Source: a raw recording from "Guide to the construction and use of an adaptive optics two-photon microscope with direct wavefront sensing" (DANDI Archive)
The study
Tissue distorts the excitation beam and degrades two-photon images deep in the brain. The authors describe a microscope that measures this distortion using a red-shifted dye in the blood serum and corrects the beam with adaptive optics. Demonstration recordings come from barrel (whisker) cortex of living mice.

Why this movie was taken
It is one of the demonstrations, made to test whether fine neuronal structures and their activity can be resolved in deep layers. It shows cell bodies and dendrites of Rbp4-positive neurons in layer 5 of a 60-day-old male Rbp4-Cre mouse, with adaptive optics in use. The single grey panel is fluorescence of the red calcium indicator jRGECO1a (1030 nm excitation), which brightens when a neuron fires. Pixels are 0.4 µm, so the field is about 160 µm wide. Raw frames, taken at 5.55 per second, were averaged in pairs (about 0.36 s per movie frame); this 59.1 s clip is an excerpt (raw frames 222-551 of 1101), lightly smoothed, with fixed contrast. No motion or bleaching correction was applied in making the clip; any earlier processing is not stated. The source is named "combined", so separate trials may be joined with gaps removed. No stimulus or behaviour is recorded.

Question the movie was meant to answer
Can cell bodies and dendrites be resolved in layer 5 in vivo, and does their calcium signal change over time, and if so in which structures and when?

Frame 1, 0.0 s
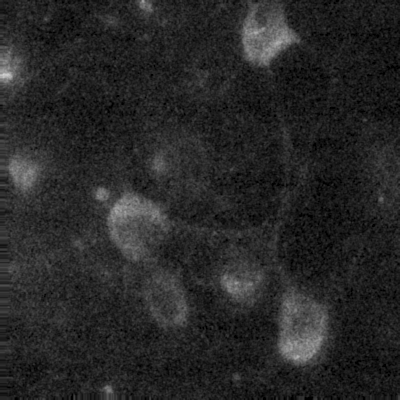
These are layer 5 pyramidal neurons, main output cells of barrel cortex, which combine input on basal dendrites near the soma with input on an apical dendrite that climbs toward the brain surface. When such a neuron spikes, voltage-gated channels admit calcium into soma and dendrites. jRGECO1a binds it and brightens within tens of milliseconds, then fades over several hundred as pumps clear the calcium, so at about 0.36 s per frame single spikes blur together and bursts should show best. The recording asks whether this can be followed per cell and per dendrite at depth.

At this moment the field looks quiet, with several somata at moderate brightness and none near saturation, though one frame cannot separate resting calcium from indicator expression or focus. The large somata, roughly 20–30 µm long, have a brighter rim around a dimmer centre, as expected if the indicator is largely kept out of the nucleus. Thin, faint processes cross the neuropil between them, probably basal dendrites or axons. The compact spot of about 6 µm beside the left-central soma is probably an apical dendrite cut across as it rises through the plane; whether it belongs to that soma cannot be told here. Dim, blurred cells probably lie partly out of focus.

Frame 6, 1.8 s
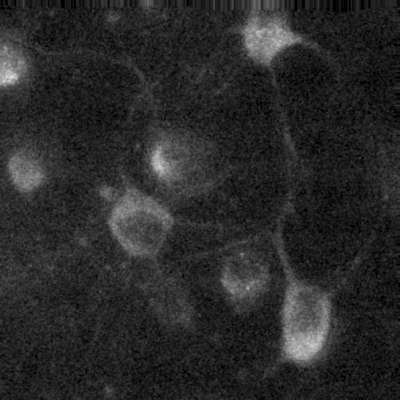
The lower-right neuron probably fired a brief burst. Its soma brightens from about 0.7 s, peaks near 1.1 s and is already fading by 1.4 s. Its dendrites brighten with it: the tapering trunk, a branch of it running on past the upper-edge cell, a diagonal side branch and a process from the opposite pole all stand out at 1.1 s. That pattern fits spikes spreading back into the dendrites and opening calcium channels there, though the pair-averaged frames cannot show which compartment led. The long process seen faintly at the start joins this soma near its base, so that part is its dendrite rather than an axon.

By 1.8 s the dim cell above the left-central soma has about doubled its signal, and a thin process arcing away from its upper pole appears with it. The upper-edge neuron, with its shoulder process and the dendrite from its base, also brightens. Both may be starting to fire. The tissue moved in depth as well, since the left-central soma shows a clearer dark nucleus and the cell below it has faded, so focus could explain part of both rises.

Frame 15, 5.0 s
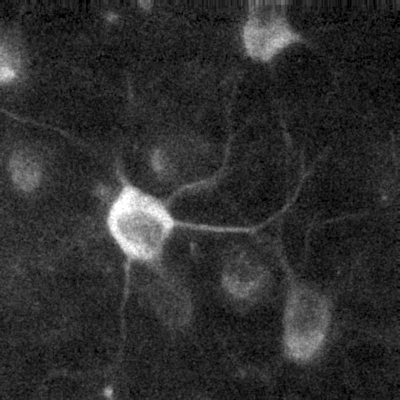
The left-central neuron has just fired, probably a burst stronger than the lower-right cell's. Its soma is dim through 4.3 s, rises slightly at 4.7 s and by 5.0 s is about three times its baseline. Its outline and dimmer nucleus hardly change, so calcium entry explains this better than refocusing. The horizontal dendrite, barely visible before, brightens out to its bend and beyond, and further processes appear above and below the soma, as expected if spikes invade several dendrites at once. The compact spot beside the soma changes little, which argues against its being this cell's apical dendrite.

Three other cells fired earlier in this interval. The dim cell above the left-central soma peaks at 2.2–2.5 s, with its upper dendrite bright, and then clears its calcium over about two seconds, so it did fire. The lower-right neuron bursts a second time at 2.5 s: its soma rises again from a partly recovered level, and its trunk, the branch beyond and the diagonal side branch reappear. The upper-edge neuron peaks in that same frame with its shoulder and basal dendrites. These three thus fire close together, whereas the left-central cell fires alone more than two seconds later.

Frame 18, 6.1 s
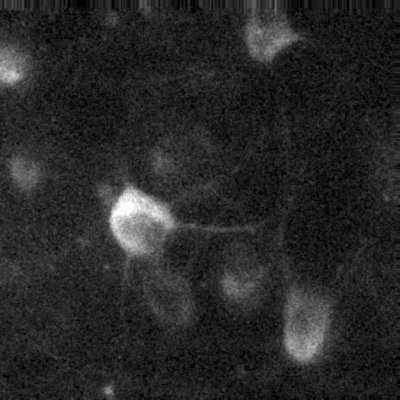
The left-central neuron's burst peaks at 5.4 s and recovery then begins, with its thin dendrites losing signal sooner than its soma. Soma and horizontal dendrite are both at their brightest at 5.4 s. One frame later the soma has lost only about a fifth of its rise, whereas the dendrite has lost about two thirds, and its stretch beyond the bend has almost vanished. A thin dendrite has more membrane for its volume, so its pumps can clear calcium faster than those of a large soma, which probably explains part of this difference.

Focus explains some of it too. The process at the soma's upper pole is still distinct at 5.8 s but nearly gone at 6.1 s, just as the nuclear outline softens and the cell below regains a faint rim. Such an abrupt loss suggests the tissue moved in depth, so dendritic decay rates cannot be read directly. The soma at the upper edge dims as well, and no other cell shows a clear new transient.

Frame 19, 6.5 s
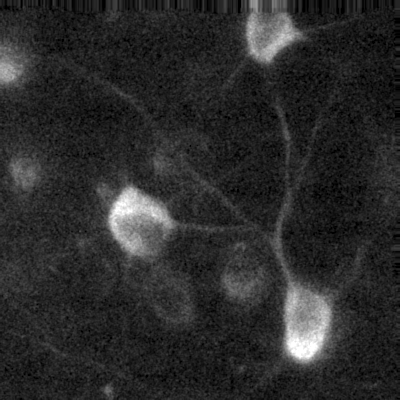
The lower-right neuron has fired again, probably a burst stronger than either of its earlier ones. Within one frame its soma goes from moderate to the brightest in the field, and its trunk lights up from the soma to a fork and along both branches beyond. A diagonal side branch joining the trunk and a faint process near the soma's far shoulder appear too, consistent with spikes invading much of the dendritic tree.

The upper-edge neuron brightens in the same frame, along with thin processes at its base and side, so the two cells probably fired within about 0.4 s of each other. The same pair also brightened together near 2.5 s. Shared input could do this, but two coincidences do not show it. One branch of the fork points toward the upper soma, so its far end could belong to either cell.

Refocusing contributes, since the central cell, between the left-central and lower-right ones, now shows a rounder outline and the left-central cell's lower process has faded. It cannot easily explain everything: the left-central soma keeps fading, and several other cells barely change.

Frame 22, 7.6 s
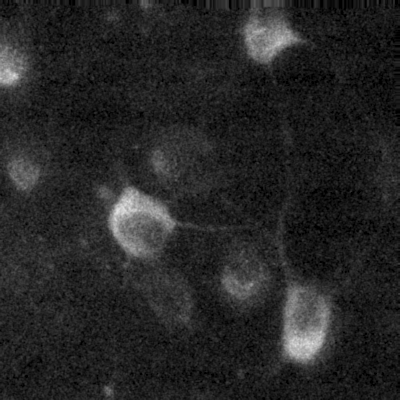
The lower-right neuron is clearing the calcium from its latest burst, and its dendrites again lose signal sooner than its soma. The soma dims steadily over about a second but remains bright at its base, while the trunk weakens and is only a faint thread by 7.6 s. The left-central cell's nearby horizontal dendrite stays visible meanwhile, so a general loss of focus is unlikely to explain the trunk's decline. Faster clearance in thin dendrites probably contributes. The diagonal side branch, however, almost disappears within one frame, so it may also have left the focal plane.

The upper-edge neuron peaks one frame later, at 6.8 s, and then fades more gently. At 6.8 s the fork's left branch can be followed almost to this cell's base, so it may be that cell's dendrite overlapping the trunk rather than a branch of the lower-right cell.

The left-central soma continues its slow decline, still bright over two seconds after its burst, as a large calcium load would allow. No cell shows a clear new transient.

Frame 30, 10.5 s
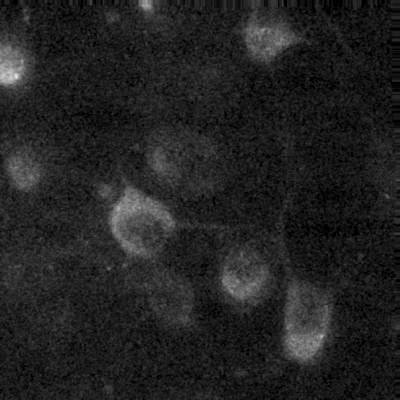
The three recently active neurons keep clearing calcium, and none of them shows a new burst. The lower-right, left-central and upper-edge somata dim gradually over about three seconds, while the left-edge soma stays bright and the central one does not dim, so bleaching or a field-wide loss of signal is unlikely to explain the decline. jRGECO1a's own decay after a single spike is under a second, so these long tails probably reflect large calcium loads, perhaps with sparse continuing spikes that cannot be resolved here.

The lower-right trunk was already faint at 7.6 s and changes little more, remaining just traceable at 10.5 s while its soma is still falling. This supports the earlier idea that the dendrite clears calcium sooner than the soma. The left-central cell's horizontal dendrite also weakens but persists.

The central soma gains a slightly fuller rim with no dendrite lighting up. A small focus shift probably explains this better than a burst, especially as a thin diagonal process comes faintly into view beside the upper-edge cell by 10.1 s.

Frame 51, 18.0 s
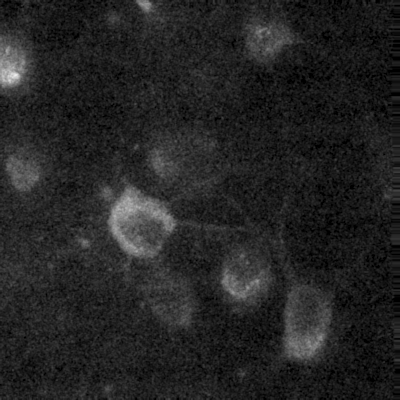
The left-central neuron has probably fired twice more, in bursts weaker than its first. Its soma brightens at 11.9 s, peaks at 12.3 s, falls back by 15.5 s, then almost doubles within one frame at 15.9 s and is fading at 18.0 s. Its horizontal dendrite strengthens on both occasions, and at 15.9 s the upper-pole and shoulder processes appear too. The soma's outline and dark nucleus stay much the same, so renewed calcium entry explains this better than refocusing. The lower-right cell, which lies in the same plane, keeps dimming throughout. The compact spot beside the left-central soma again does not clearly follow it.

The upper-edge neuron brightens at 12.3 s, when the left-central cell peaks, to about twice its preceding level, probably a weaker burst, and then decays over about three seconds. A thin process can be traced at that moment from its base down toward the lower-right trunk. This strengthens the earlier suggestion that the fork's left branch is this cell's dendrite, though a small focus shift could also have revealed it.

A small spot left of the left-central soma stands out only at 18.0 s; it could be a local calcium signal or a process moving into focus.

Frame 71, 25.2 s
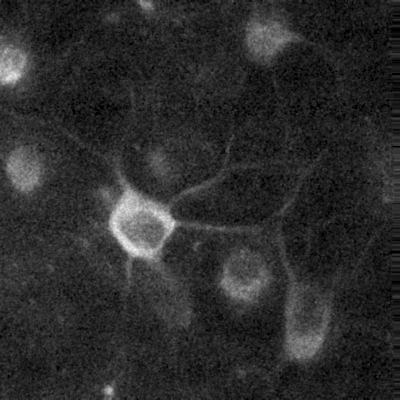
The left-central neuron has fired twice in this interval, with similar strength. At 18.4 s its soma brightens sharply before the previous load has cleared, along with its upper-pole, shoulder and horizontal dendrites and a process below, and then recovers to baseline by about 24 s. At 25.2 s it bursts again and the same set of dendrites lights up, including a forked one off its shoulder. Signal in so many dendrites at once fits spikes invading the tree, though a small focus shift may help reveal the finest branches. The compact spot again does not follow.

In both bursts the horizontal dendrite appears to run past its bend into the right branch of the fork, so that stretch probably includes a dendrite of this cell. The lower-right trunk also brightens at 25.2 s but its soma only slightly, suggesting at most weak firing or refocusing.

The small cell at the left fires a separate burst, rising at 22.7 s, peaking at 23.1 s and fading from then on. A long thin process coming down from the top of the field brightens and fades with it. It may belong to this cell or to one active with it, or may only have passed through focus. The upper-edge soma brightens modestly from 23.8 s, when a thin process runs from its base to the trunk. The small spot returns at 22.3–24.1 s while the left-central soma is dim, so it does not track that cell's firing.

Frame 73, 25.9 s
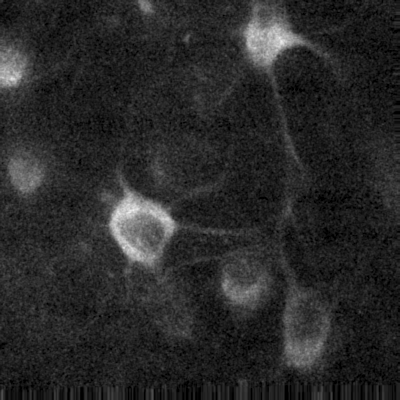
The tissue has probably moved in depth just as the left-central neuron begins to recover, so this interval mixes refocusing with calcium change. That neuron's soma stays near its peak at 25.6 s and is only slightly dimmer by 25.9 s, yet its forked shoulder dendrite, distinct at 25.6 s, is almost gone one frame later. Clearance in thin dendrites may contribute, but a new faint process appears below the soma in the same frame and the central cell's rim narrows to a crescent, which points to a different plane.

The upper-edge neuron brightens sharply at 25.9 s, together with its shoulder process and the dendrite from its base. It may have fired, but its soma also reveals more of its upper end, so focus could explain much of this. The basal dendrite can now be followed continuously from the soma toward the lower-right trunk, the best evidence yet that it belongs to the upper-edge cell. Its lower stretch seems to veer past the trunk, fitting overlap rather than a branch. The lower-right soma shows no burst.

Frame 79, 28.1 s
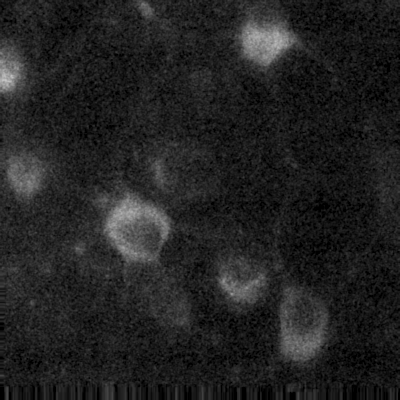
The left-central neuron is clearing calcium, and the upper-edge neuron reaches the peak of its own rise before it does the same. The left-central soma dims gradually over about two seconds. The upper-edge soma brightens a little further to a peak near 26.7 s, so calcium entry probably continued beyond 25.9 s, and it fades clearly only from 27.7 s. Its basal dendrite weakens sharply at 27.4 s, while the soma is still bright, and its shoulder process thins too. This sequence resembles the earlier recoveries, which makes a burst in the upper-edge cell more likely, though focus remains a factor.

At 26.7–27.0 s this basal dendrite appears to run directly into the lower-right trunk's line, so the apparent veer past it noted at 25.9 s is less secure; a projection this thin cannot separate overlap from branching.

The last step is probably another small depth shift. The left-central cell's horizontal dendrite is still distinct at 27.7 s but almost gone at 28.1 s, when the small spot left of that soma is faintly visible again. The spot's return as dendrites vanish favours a process entering focus over a local calcium signal. The lower-right soma shows no clear transient.

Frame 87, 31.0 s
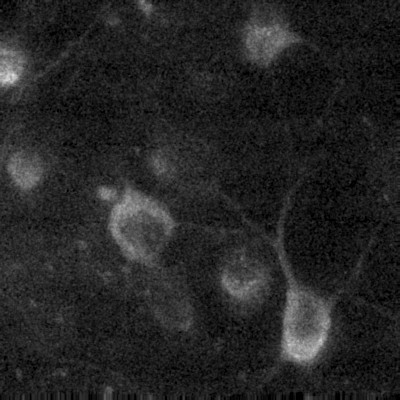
The lower-right neuron has fired again, probably in a burst. Its soma stays dim through 30.6 s and is bright one frame later, along with its trunk, the diagonal side branch and processes at its far shoulder, as expected if spikes spread back into several dendrites. The tissue also shifted: the compact spot sharpens and a diagonal process appears beside the left-edge cell. Refocusing may therefore reveal some branches, but the central and left-central somata do not brighten with them.

The trunk brightens into the fork's right branch while the left-central cell does not burst, whereas at 25.2 s that line lit up with the left-central cell and not with a lower-right burst. Each cell therefore probably has its own dendrite there. The two approach from points several micrometres apart, the trunk on one side and the left-central cell's bend on the other, and then overlap in projection. The stretch toward the upper-edge cell stays faint, which favours overlap over branching there too.

The upper-edge soma keeps clearing calcium. A long dendrite crosses below it at 29.2–29.5 s, then vanishes. It can be followed back to the left-central cell's shoulder and matches the fork seen there at 25.2 s; that soma does not brighten, so a brief pass through focus explains it best.

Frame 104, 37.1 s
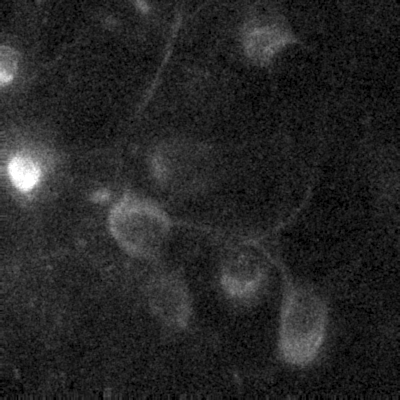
The small neuron at the left has fired, probably in a strong burst. Its soma holds a moderate level through about 36.8 s and is the brightest cell by 37.1 s, with much the same outline while the other somata stay level or dimmer, so calcium entry explains this better than refocusing. A long dendrite near the upper edge appears in the same frame, as it did with this cell's burst at 23.1 s. It may belong to this cell or to one active with it, although a return to the same plane could also show it twice; no connection to the soma can be traced.

Before this, the lower-right neuron's burst reached its peak at 31.4 s, one frame after its onset. Its trunk, the branch running on past the upper-edge cell and the diagonal branch could then be followed far across the field, as expected if spikes had spread well into the tree. It cleared this load over several seconds, its trunk becoming a faint thread by about 34 s while its soma base stayed brighter.

The tissue also moved in depth by 37.1 s: a process from the lower-right soma now bends toward the left-central cell's horizontal dendrite, and a curved branch continues beyond that bend. This fits dendrites of the two cells overlapping in projection.

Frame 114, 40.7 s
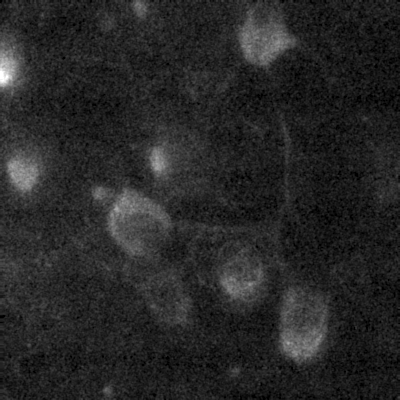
The small left neuron is clearing the calcium from its burst. Its soma dims steadily from 37.8 s and is only moderately bright by 40.7 s, with its outline little changed, as expected for a large calcium load pumped out over several seconds.

The left-edge neuron probably fired at 40.0 s. Its soma nearly doubles within one frame and is still bright at 40.7 s, with no comparable sideways shift of the tissue, and a forked thin process beside it stands out in that same frame. That process could be its dendrite, though no connection to the soma can be followed.

The dim cell above the left-central soma brightens from 40.4 s, probably from the start of renewed firing. At 40.7 s the upper-edge soma and its probable basal dendrite brighten weakly; the central soma also gains a rounder outline, so a depth shift probably contributes. The basal dendrite's lower end fades near the trunk, leaving overlap or branching unresolved. By 37.8 s the lower-right trunk ran upward again, so its bend at 37.1 s reflected a brief change of plane; the long dendrite near the upper edge also faded quickly.

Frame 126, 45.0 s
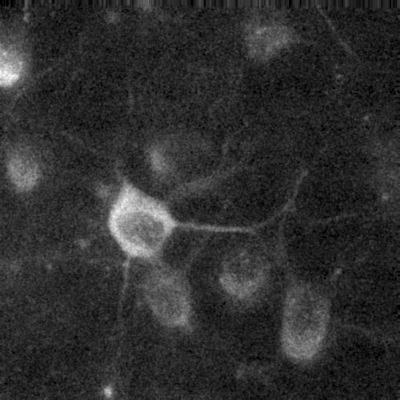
The left-central neuron has fired again, probably in a strong burst. Its soma stays dim through 44.3 s, begins to rise at 44.7 s and is bright by 45.0 s, along with its upper-pole process, horizontal dendrite and a thin process from its base, as expected if spikes spread through several branches. The basal process could be a dendrite or the axon. The cell below it more than doubles its signal at the same time and may have fired too. The tissue also moved in depth, since fine processes appear across the field, so refocusing probably contributes to that cell and to the finest branches, but cannot easily explain so large a rise in the left-central soma and its attached dendrite.

The horizontal dendrite runs continuously past its bend into the fork's right branch while the lower-right trunk stays faint. This supports a branch of the left-central cell there, overlapping the lower-right neuron's own.

Earlier, the dim cell above the left-central soma was active for several seconds, staying well above baseline from 41.1 s and peaking at 43.2 s, when the dendrite arcing from its upper pole was visible; it had nearly recovered by 45.0 s. The small left cell showed a weaker second rise at 41.1 s. The left-edge soma kept fading slowly, and the lower-right cell brightened slightly around 42.2 s, perhaps from weak firing.

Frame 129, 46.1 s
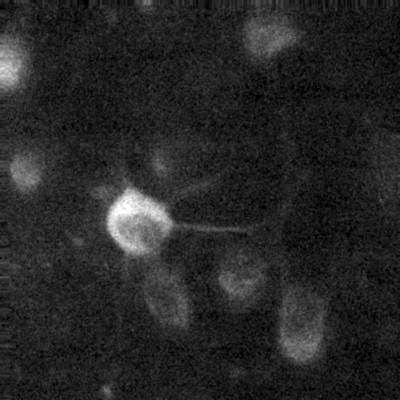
The left-central neuron's burst reaches its fullest spread at about 45.4 s, and recovery then begins in the dendrites. Its soma brightens further at 45.4 s, so calcium entry probably continued past 45.0 s. The upper-pole process, the curved shoulder dendrite climbing toward the upper-edge cell, the basal process and the horizontal dendrite are all bright together, as expected if spikes invaded much of the tree.

At its bend the horizontal dendrite appears to divide, sending a thin twig toward the lower-right soma and a stronger branch upward that splits again. The lower-right soma shows no burst, so this upward branch probably belongs to the left-central cell. The lower-right trunk is faintly visible at 45.8 s as a separate line, fitting overlap between dendrites of the two cells.

By 46.1 s the soma has lost only about a quarter of its rise, while the far branches have almost vanished. Faster clearance in thin dendrites probably contributes, but the basal process fades abruptly at 45.8 s as the upper-edge soma sharpens, so a depth shift is also likely.

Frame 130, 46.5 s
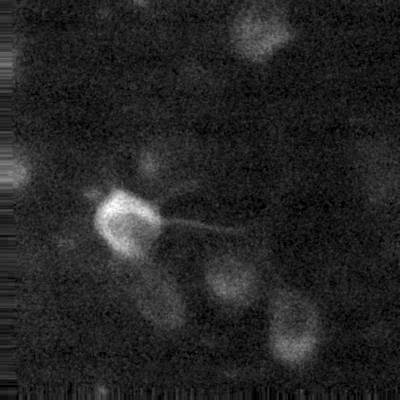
The whole tissue has moved, probably because the brain shifted with breathing or movement of the mouse, so this interval says little new about firing. All the somata slide together by roughly 4–5 µm, and the left-edge soma is lost at the border of the field rather than silenced.

The plane changed too: the central soma loses its crescent and looks evenly filled, the lower-right soma shows a clearer dark nucleus, and the left-central soma's rim thins on its lower right side, where the nucleus now reaches almost to the edge. That soma is slightly dimmer but still by far the brightest, as expected while it clears a large calcium load.

Its horizontal dendrite is fainter, slopes differently and fades out near its bend, while the upper-pole and shoulder processes are nearly gone. Clearance probably continues in them, but a tilted or shifted plane could produce the same loss, so no decay rate can be read here. No cell shows a new burst.

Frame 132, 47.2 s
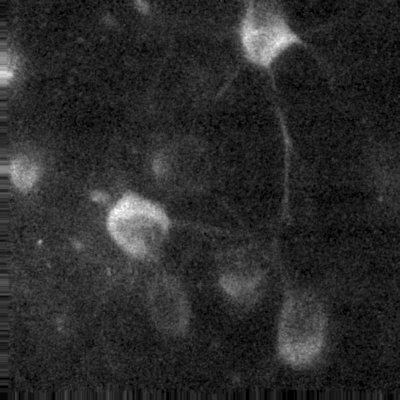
The upper-edge neuron has probably fired a burst. Its soma strengthens slightly at 46.8 s and is as bright as the left-central soma by 47.2 s, and its shoulder process, a short process off its base and the long basal dendrite light up with it, as expected if spikes invade several dendrites. The tissue is also sliding back and the central cell regains its crescent, so refocusing probably sharpens these branches. It is unlikely to be the whole cause, because the lower-right and central somata do not brighten comparably.

The basal dendrite stays bright down to the lower-right trunk, where its signal drops sharply. The faint trunk continues slightly to one side, toward a soma with no burst. This favours two overlapping dendrites over a branch, although movement during the scan could also create such an offset.

The left-central soma keeps clearing calcium, and its horizontal dendrite, distinct at 46.8 s, is now barely traceable. The left-edge soma's partial return confirms that it was displaced, not silenced.

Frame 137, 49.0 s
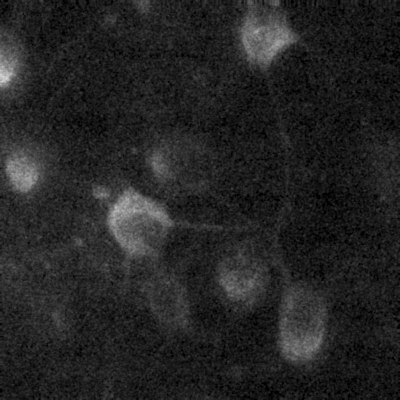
The upper-edge and left-central neurons are both clearing calcium, and no cell shows a clear new burst. The upper-edge soma is still bright at 47.9 s and dims gradually to 49.0 s, while its basal dendrite weakens quickly and is almost untraceable by 48.3 s. This again fits faster clearance in a thin dendrite, but the dendrite faintly reappears at 49.0 s as its soma continues to dim. The central soma fills out and the lower-right trunk returns in that same frame, so a depth shift probably hid part of the dendrite and then restored it.

The left-central soma also declines steadily, nearly four seconds after its burst peaked. Its horizontal dendrite becomes more distinct at 47.9 s, weakens and then returns at 49.0 s without any rise in the soma, which favours refocusing over renewed firing.

At 49.0 s the basal dendrite and trunk form a nearly continuous faint line with a small jog, so overlap remains unproven.

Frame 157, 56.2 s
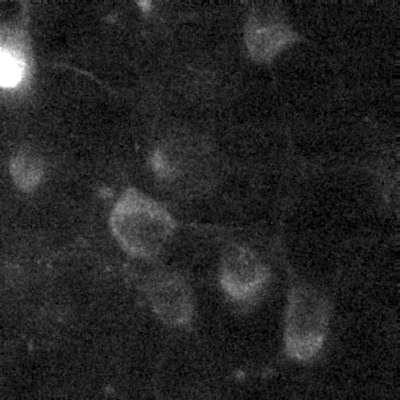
The left-edge neuron has just fired, probably in a strong burst. Its soma is steady through 55.5 s, rises sharply at 55.9 s and by 56.2 s is so bright that its interior is clipped, hiding the peak. A curved process reaching toward the field's interior lights up with it, as expected if spikes invade a dendrite; a gap near the soma leaves the connection unproven. The tissue hardly shifts over these frames, so displacement cannot explain so large a selective rise.

Earlier, the dim cell above the left-central soma probably fired at least twice. After a slow rise from about 49 s its signal almost doubles at 50.8 s, sags, and jumps again to a higher peak at 52.3 s, then returns nearly to baseline by about 55 s while its neighbours change little. A process arcing away from its upper pole and dividing, as at 2.2–2.5 s and 43.2 s, brightens at both peaks, so it is very probably this cell's dendrite. It lies apart from the left-edge cell's process.

The left-central soma keeps clearing calcium. The upper-edge soma fades, then brightens modestly and changes outline near 55 s, probably refocusing.

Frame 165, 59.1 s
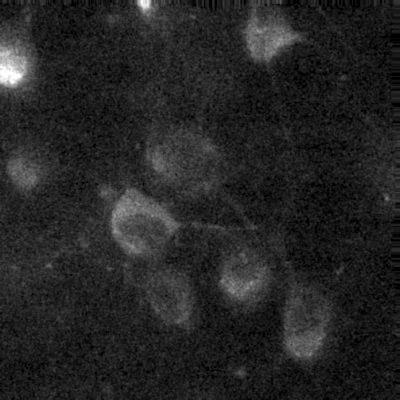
The left-edge neuron is clearing the calcium from its burst. Its clipped region shrinks from 56.6 s, and by 59.1 s its soma is still bright but mostly below saturation. Its curved process is much weaker by 56.6 s and nearly gone by 57.3 s, which fits faster clearance in a thin dendrite, although a faint return at 58.0 s shows that focus also affects its visibility.

The upper-edge neuron probably fired briefly at 58.4 s: its soma doubles within one frame and its shoulder process and basal dendrite appear with it, then the dendrites weaken at 58.7 s while the soma stays bright. A depth shift contributes, since the dim cell above the left-central soma gains a fuller outline from 58.0 s and the left-central nucleus sharpens, while the lower-right soma hardly changes.

At 58.0–58.7 s a thin process between the left-central cell's horizontal dendrite and the lower-right soma comes into view, and by 59.1 s a diagonal one from the dim cell's side meets the dendrite's far end. The diagonal follows the side branch that lit up with the lower-right neuron's bursts, so it probably passes the dim cell rather than arising from it. The left-central and lower-right dendrites thus interweave here, and one plane cannot show which of these stretches merely cross.

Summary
Layer 5 pyramidal neurons fire spikes that open calcium channels in soma and dendrites, and jRGECO1a reports the calcium until pumps clear it. Over 59 s, individual neurons fired probable bursts, mostly at different times. The lower-right neuron fired near 1.1, 2.5, 6.5 and 31.4 s. The left-central neuron fired strongly near 5.4, 25.6 and 45.4 s and more weakly near 12.3, 15.9 and 18.4 s, the last nearly as strongly as at 25.6 s. The upper-edge neuron fired near 2.5, 6.8 and 47.5 s, and probably at 12.3, 26.7 and 58.4 s. The dim cell above the left-central neuron fired near 2.5 s, from 40.4 to 43.2 s, and at 50.8 and 52.3 s. The small left neuron fired at 23.1 and 37.1 s, with a weaker rise at 41.1 s, and the left-edge neuron at 56.2 s and probably 40.0 s. The cell below the left-central one brightened at 45.0 s, from firing or refocusing. The central neuron, between the left-central and lower-right ones, showed no clear burst. Attached dendrites often brightened within the same frame as the soma, fitting back-propagating spikes, and usually faded sooner. Somata recovered with time constants of roughly 1–2.4 s, apart from the clipped left-edge cell. Repeated tissue movement altered which branches were visible.

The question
The movie clearly answers the first part: somata with dark nuclei and attached dendrites are resolved, as at 7.6 and 46.1 s. It partly answers the second. Somatic calcium clearly changes: the left-central soma is far brighter at 46.1 s than at 0.0 or 59.1 s, and the left-edge soma stands out from 56.2 s. Dendrites brighten repeatedly with their own soma: the left-central cell's horizontal, shoulder and upper-pole processes, the lower-right trunk with its diagonal and right branches, the upper-edge cell's basal dendrite and the dim cell's arcing dendrite. The branch disputed between the left-central and lower-right cells lit up with each of them separately, so it is probably two dendrites overlapping in projection. Dendritic timing stays uncertain because focus shifts, as around 28.1 s, mimic signal loss. Without a same-field recording lacking correction, the benefit of adaptive optics cannot be judged.

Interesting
1. Neighbouring neurons mostly burst separately, with near-coincidences at 2.5 s (three cells), 6.5 s, 12.3 s and 25.2–25.9 s. Onsets fell within one frame of each other about as often as expected for unrelated cells. This could mean sparse, individually driven firing rather than one shared drive, though the events are few. I am fairly sure of the asynchrony but not its cause; longer recordings with whisker tracking and correlation analysis would test it.

2. Dendrites faded before their somata. One frame after the peaks at 5.4, 18.4 and 45.4 s, the left-central cell's horizontal dendrite had lost about two thirds of its rise and the soma less than a third. In layer 5 neurons of visual cortex, somatic calcium signals are likewise slower than dendritic ones [PMC6974354]. Thin dendrites may clear calcium faster, and somatic tails, longer than the indicator's half-decay of about 0.4 s in cortex [PMC4846379], may reflect large loads or continued spiking. I am moderately sure of the difference, less of its cause. Fast volumetric imaging with a calcium-insensitive reference label and simultaneous patch recording would separate clearance, spiking and focus.

3. The compact spot beside the left-central soma did not follow that cell's bursts, and was brightest at 31.0, 36.8 and 47.9 s instead. It may be another neuron's apical dendrite passing through. My confidence is low to moderate, since its sharpness varies with focus. A z-stack with sparse labelling could trace its parent, and paired imaging could test whether it follows that cell.

